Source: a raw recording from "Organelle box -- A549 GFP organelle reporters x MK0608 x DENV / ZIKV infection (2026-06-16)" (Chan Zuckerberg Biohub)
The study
Live human A549 lung adenocarcinoma cells carrying a GFP organelle marker and an mCherry virus reporter are filmed with or without dengue or Zika virus, in DMSO or the replication inhibitor MK-0608.

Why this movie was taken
One of 16 fields from well C1 (dengue virus, DMSO vehicle), in a collection that also films uninfected and MK-0608-treated wells for comparison. The field was not chosen for what it shows and may be uneventful. Four panels show the same field: top left, GFP-SEC61B (endoplasmic reticulum); top right, label-free phase, one plane; bottom left, mCherry pAL40, a dengue infection sensor; bottom right, merge (GFP green, mCherry magenta). From general knowledge, not the record, such sensors are anchored in the endoplasmic reticulum and enter the nucleus once the viral protease cuts them. Four frames, at 0, 6, 12 and 18 h after the first; filming began a few hours after virus was added (exact time and dose not given). Spinning-disk confocal, 0.353 µm per pixel. GFP is a maximum projection that may not span the whole cell depth. Gamma 0.7, fixed contrast; bright parts can saturate. No bleaching, drift or focus correction. Cells can move, divide or detach unseen between frames.

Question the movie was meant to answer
Do the distributions of the endoplasmic reticulum marker and the virus sensor, and the look of the cells, change over 18 h, and in which cells?

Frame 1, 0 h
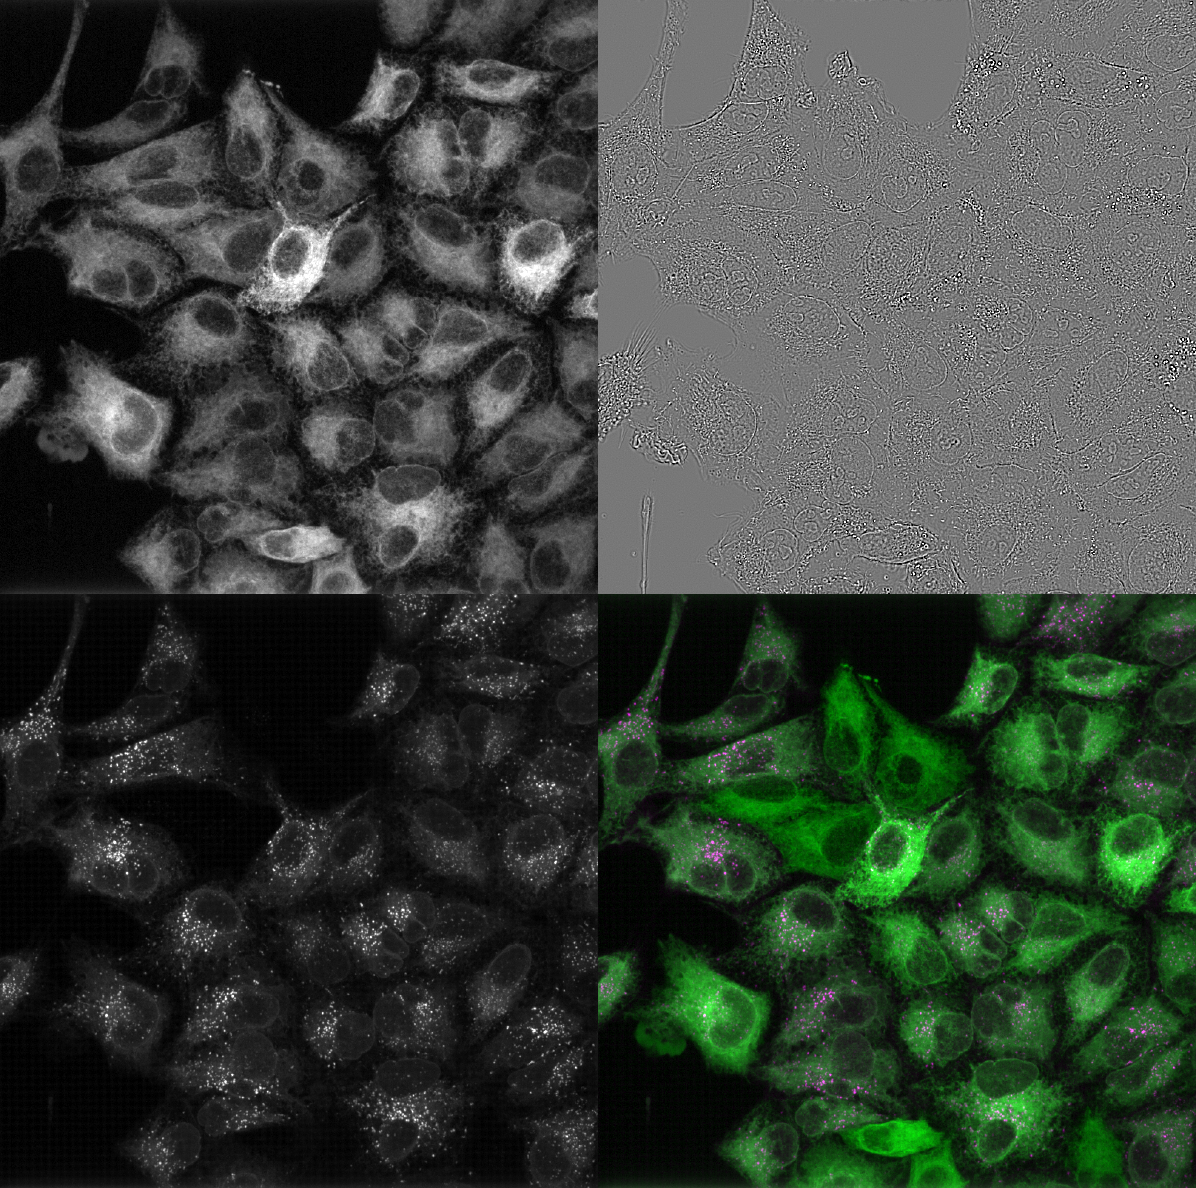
These A549 cells are being filmed early in exposure to dengue, a virus that builds its replication machinery from the endoplasmic reticulum (ER). SEC61B belongs to the translocon, the channel that feeds new proteins into the ER. From other work, dengue's polyprotein is made at this membrane, the NS2B-NS3 protease helps cut it apart, and the ER is remodelled into replication compartments. The sensor probably sits in the same membrane until that protease frees its mCherry to enter the nucleus. With only DMSO present, nothing should block replication.

At this point no cell shows clear sensor cleavage: nuclei stay dark in mCherry, outlined by a faint rim that fits tethering in the ER and nuclear envelope. The brighter mCherry puncta cluster beside nuclei; they may be lysosomes holding acid-resistant mCherry, or sensor aggregates, and do not by themselves indicate infection. SEC61B marks a perinuclear network thinning toward the cell edges, with expression varying widely; one especially bright cell is probably a high expresser. Several cells, including a group bordering the upper gap, have almost no mCherry, so the sensor cannot report infection there. Most cells are spread and attached, though a small rounded SEC61B-positive body at the left margin may be a dying cell or fragment. Dark nuclei cannot exclude virus entry or early translation.

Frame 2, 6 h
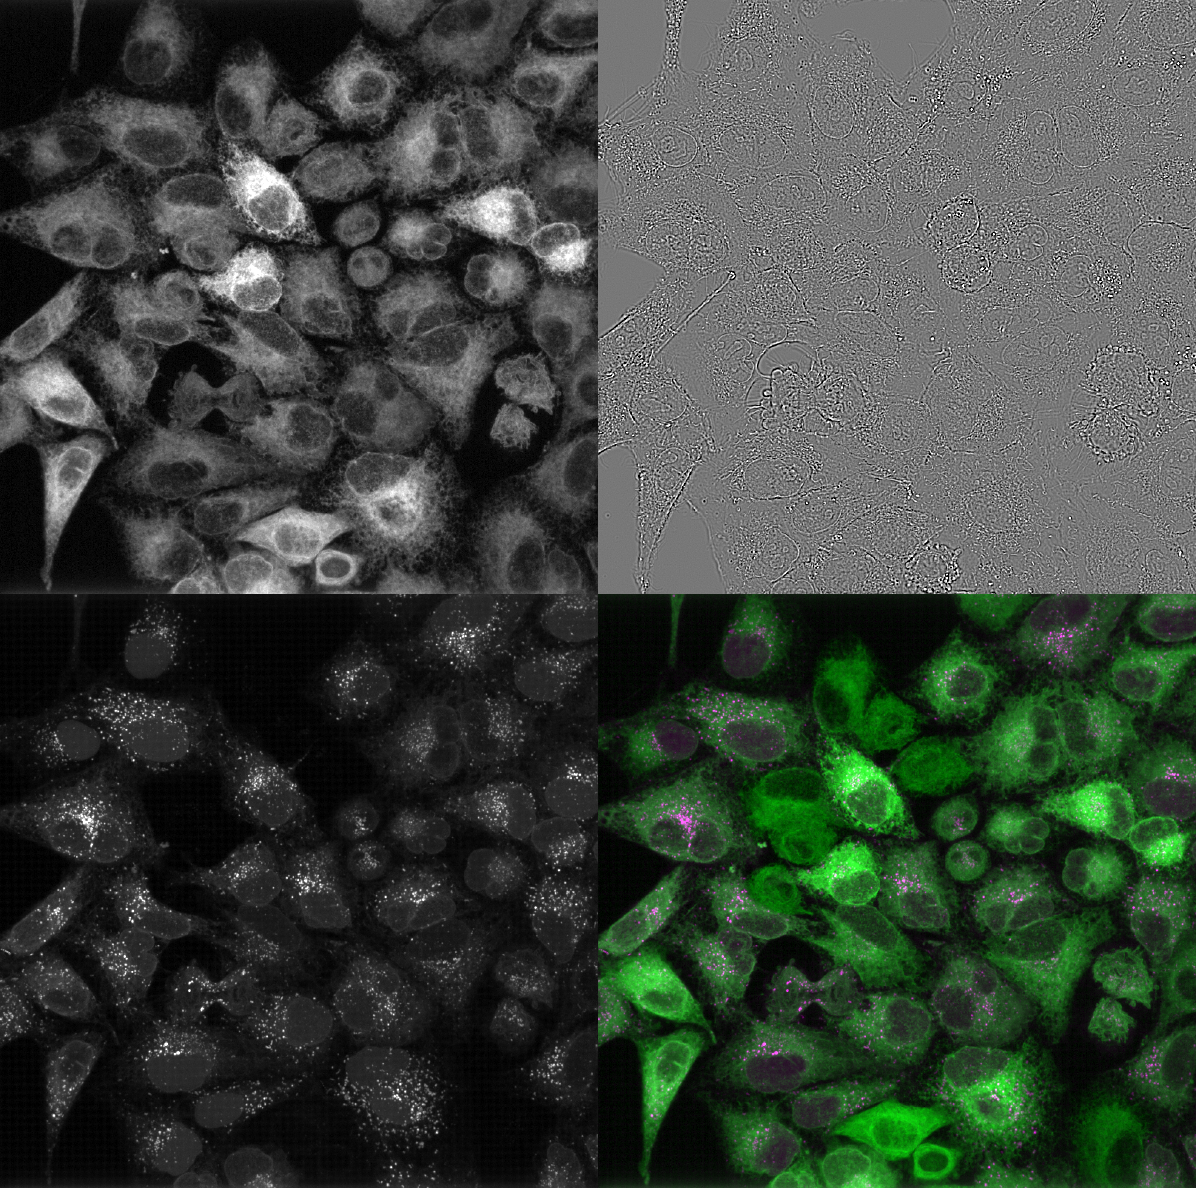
Dengue protease has probably become active in some of these cells. Nuclei that were dim at 0 h now hold a diffuse, even mCherry signal, about 1.7 times as strong on average and often above the surrounding cytoplasm, as expected if NS2B-NS3 has cut the sensor off the ER and freed it for import. This requires viral translation but does not by itself prove genome replication. The rise is still small: nuclei in uninfected fields of the same collection reach similar dim levels, so the shift across the field is more telling than any single cell. The response is uneven: a pair at upper right keeps dark nuclei, while the sensor-poor cells remain unreadable.

SEC61B still forms a perinuclear network and nuclear rim in most cells, so the sensor shifts before any obvious ER reorganisation at this resolution. The culture is also still dividing: one cell is a dumbbell, probably in cytokinesis, and a small rounded pair at the centre looks like new daughters. A ragged rounded pair at the right could be dividing or dying. Perinuclear mCherry puncta persist in cells with and without nuclear signal, supporting the view that they do not report infection.

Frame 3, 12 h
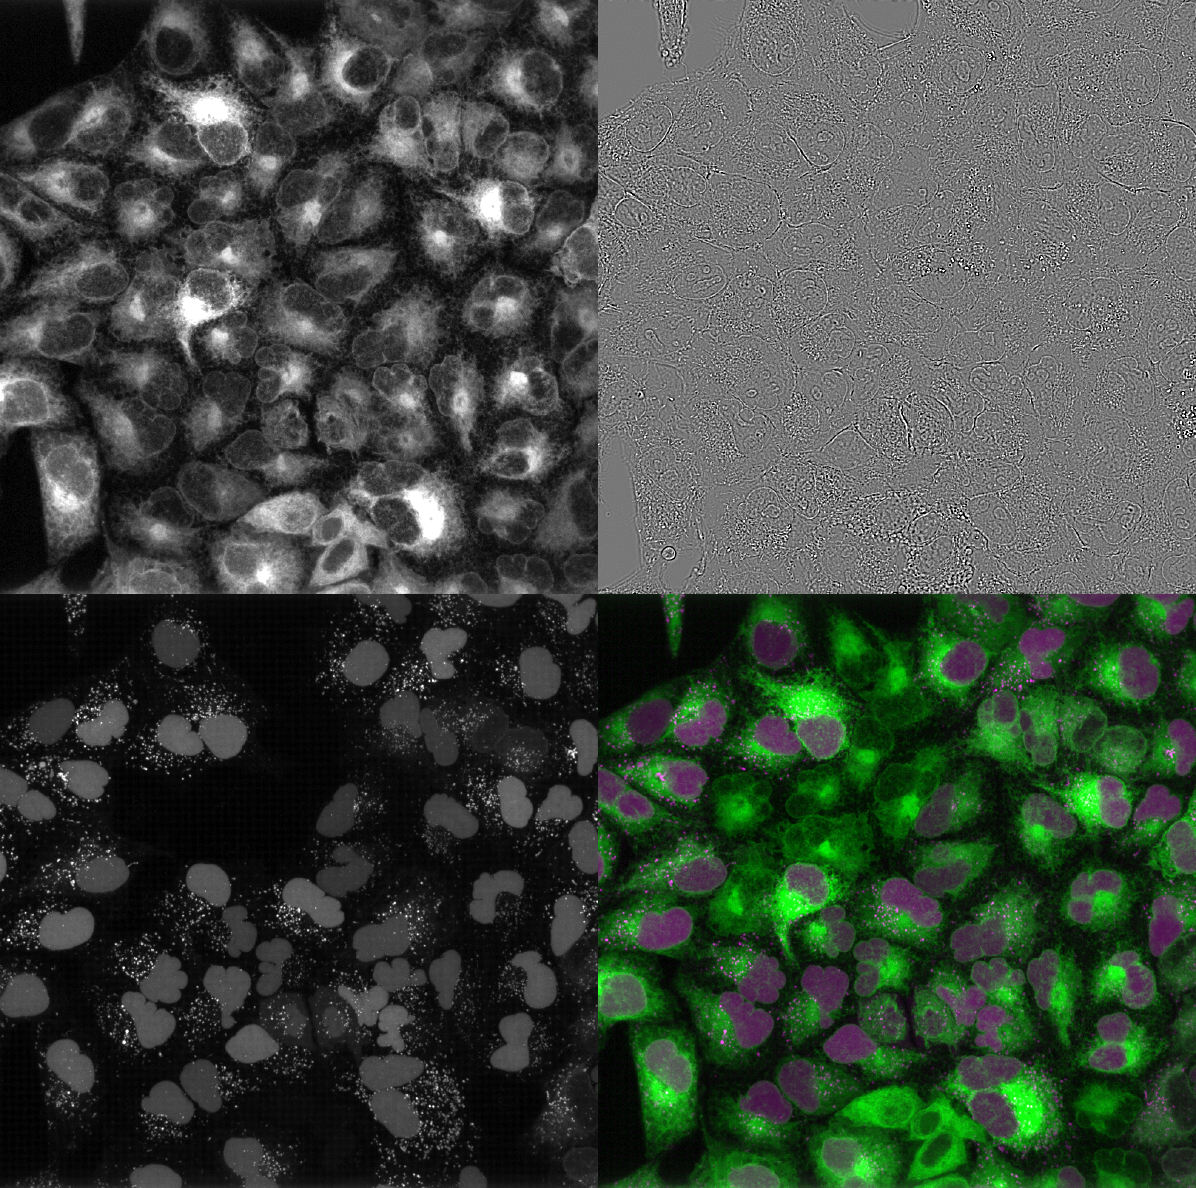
Dengue protease activity has spread and accumulated: most sensor-bearing cells now hold nuclear mCherry more than twice as bright as at 6 h, while the diffuse cytoplasmic pool has fallen, leaving mainly puncta. Uninfected fields of the same collection show no such shift, so it is probably viral cleavage.

The ER is now reorganising too. In many cells SEC61B has gathered into a dense mass beside the nucleus while the outer network has thinned, and many nuclei are notched or lobed, often facing that mass. In other work, Zika gathers the ER into one compartment that bends the nucleus beside it, and dengue builds a similar one (PMC8699624), which probably explains both changes; SEC61B itself does not mark replication sites, and some nuclei are lobed without infection.

Several sensor-poor cells in the upper centre also show compact ER, so they are probably infected despite lacking a readout. A cluster at upper right keeps weaker nuclear mCherry and more even ER, suggesting later or no infection.

Some cells that have cleaved the sensor can probably still divide: a facing pair below the centre, separated by a fresh cleft, has wrinkled ER and mCherry filling the cytoplasm and only moderately concentrated in the nuclei. They are probably new daughters re-importing mCherry that mixed with cytoplasm when the nuclear envelope opened. The monolayer remains attached, without widespread death.

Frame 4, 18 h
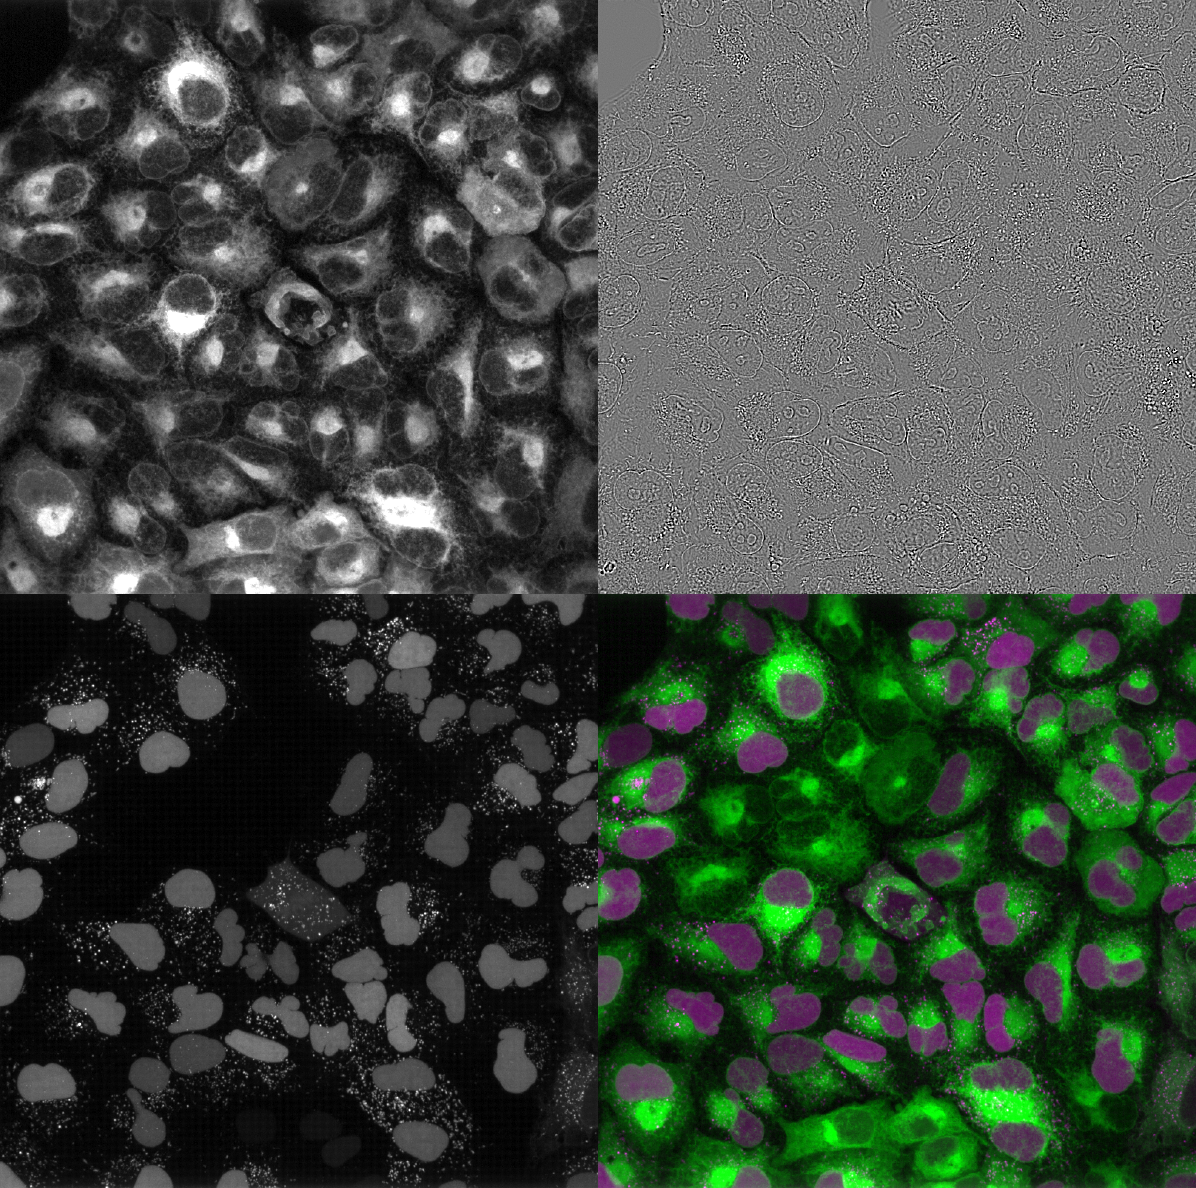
Dengue-exposed cells are consolidating their ER while sensor cleavage slows. In most of them SEC61B forms a sharper, denser mass beside the nucleus, sometimes with a hollow centre, and many nuclei curve around it. In other work, dengue and Zika make such ring-shaped ER compartments, and in Zika the centrosome sits in the core and is needed for the ring, though compact masses still form without it or microtubules (PMC8699624). Remodelled membrane therefore probably collects around the centrosome here, though stress or SEC61B overexpression could contribute. Nuclear mCherry has risen only by about a fifth since 12 h, as expected if most of the tethered sensor is used up or turnover is catching up with import.

Late responders are catching up: the upper-right group now has brighter nuclei and compact ER, and the lower sensor-poor group, whose ER was even at 12 h, has gained dense ER patches and slightly more of its very faint nuclear mCherry. Cells at the lower right edge still have dark nuclei and diffuse ER.

One central cell has mCherry throughout its body and a ring of partly vesiculated SEC61B around a dark core, where phase shows a cluster of short rods that look like condensed chromosomes. It has probably entered mitosis after cleaving the sensor, so its nuclear pool mixed with the cytoplasm; its total mCherry matches that of its neighbours' nuclei. A dying cell with a leaky nucleus remains possible. Elsewhere cells remain attached and have filled the lower-left gap.

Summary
Dengue makes its polyprotein at the ER, where its NS2B-NS3 protease helps cut it apart. The sensor probably sits in the same membrane until that protease frees its mCherry to enter the nucleus, while SEC61B shows the shape of the ER. At 0 h nuclei were dim in mCherry and the ER spread as a perinuclear network. By 6 h many nuclei held somewhat more mCherry, still within the range of uninfected cells, and most ER looked ordinary. By 12 h most sensor-bearing cells had nuclei more than twice as bright, the diffuse cytoplasmic pool had fallen, and SEC61B had gathered beside many nuclei that were notched or lobed. By 18 h nuclear mCherry had risen only about a fifth further, the ER masses were denser, and late responders had largely caught up. Viral remodelling around the centrosome is a probable explanation, not a demonstrated one. Most cells stayed attached, and some that had cleaved the sensor probably still divided.

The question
Yes, both distributions change, so the movie answers the descriptive question clearly. Sensor mCherry moves into nuclei mainly between 6 and 12 h in most readable cells, then rises slowly to 18 h. SEC61B compacts mainly between 6 and 18 h, including in several sensor-poor cells. Cells at the lower right edge keep dark nuclei and diffuse ER. Phase shows a crowded, attached layer without widespread death. Another field of this well behaves alike, while two uninfected fields show neither sustained nuclear filling nor ER compaction, so both changes are probably viral. In one infected field with MK-0608, fewer nuclei fill, and later, and the ER stays mostly spread, so strong compaction probably needs replication. The movie only partly answers which cells are infected: sensor-poor cells cannot report, weak nuclear signal overlaps the uninfected range, and cells cannot be followed reliably across 6 h gaps.

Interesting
First, nuclei become notched and often curve around the ER mass at 12 and 18 h. Zika's ER compartment bends the nucleus in the same way (PMC8699624). Membrane or cytoskeletal forces may deform the nuclei; failed division could also lobe them, and some uninfected nuclei are lobed too. I am confident of the association, not the cause. Lamin, tubulin and vimentin imaging would test it, with microtubule depolymerisation; earlier work on Zika found that ER gathering itself survives that treatment (PMC10754076).

Second, cleavage and ER compaction can separate. At 18 h two neighbouring cells at the right have bright nuclei but SEC61B spread throughout a smooth-edged body, and under MK-0608 many nuclei fill while the ER stays spread; sensor-poor cells, by contrast, compact their ER. Protease made early may suffice for cleavage, while compaction may need more viral protein. The two cells could instead be rounding or dying. Confidence is moderate. Frequent imaging followed by NS3 and double-stranded RNA staining would help.

Third, cells with cleaved sensor probably still divide. A facing pair at 12 h and a central cell at 18 h hold mCherry throughout the cell, as expected when the nuclear envelope opens; the second has a rod-like cluster in an ER-free core, as mitotic-looking uninfected cells do. Confidence is moderate for the pair and lower for the single cell, which could be dying. Whether infection slows the cycle cannot be judged from four frames; shorter intervals and a chromatin marker would test it.

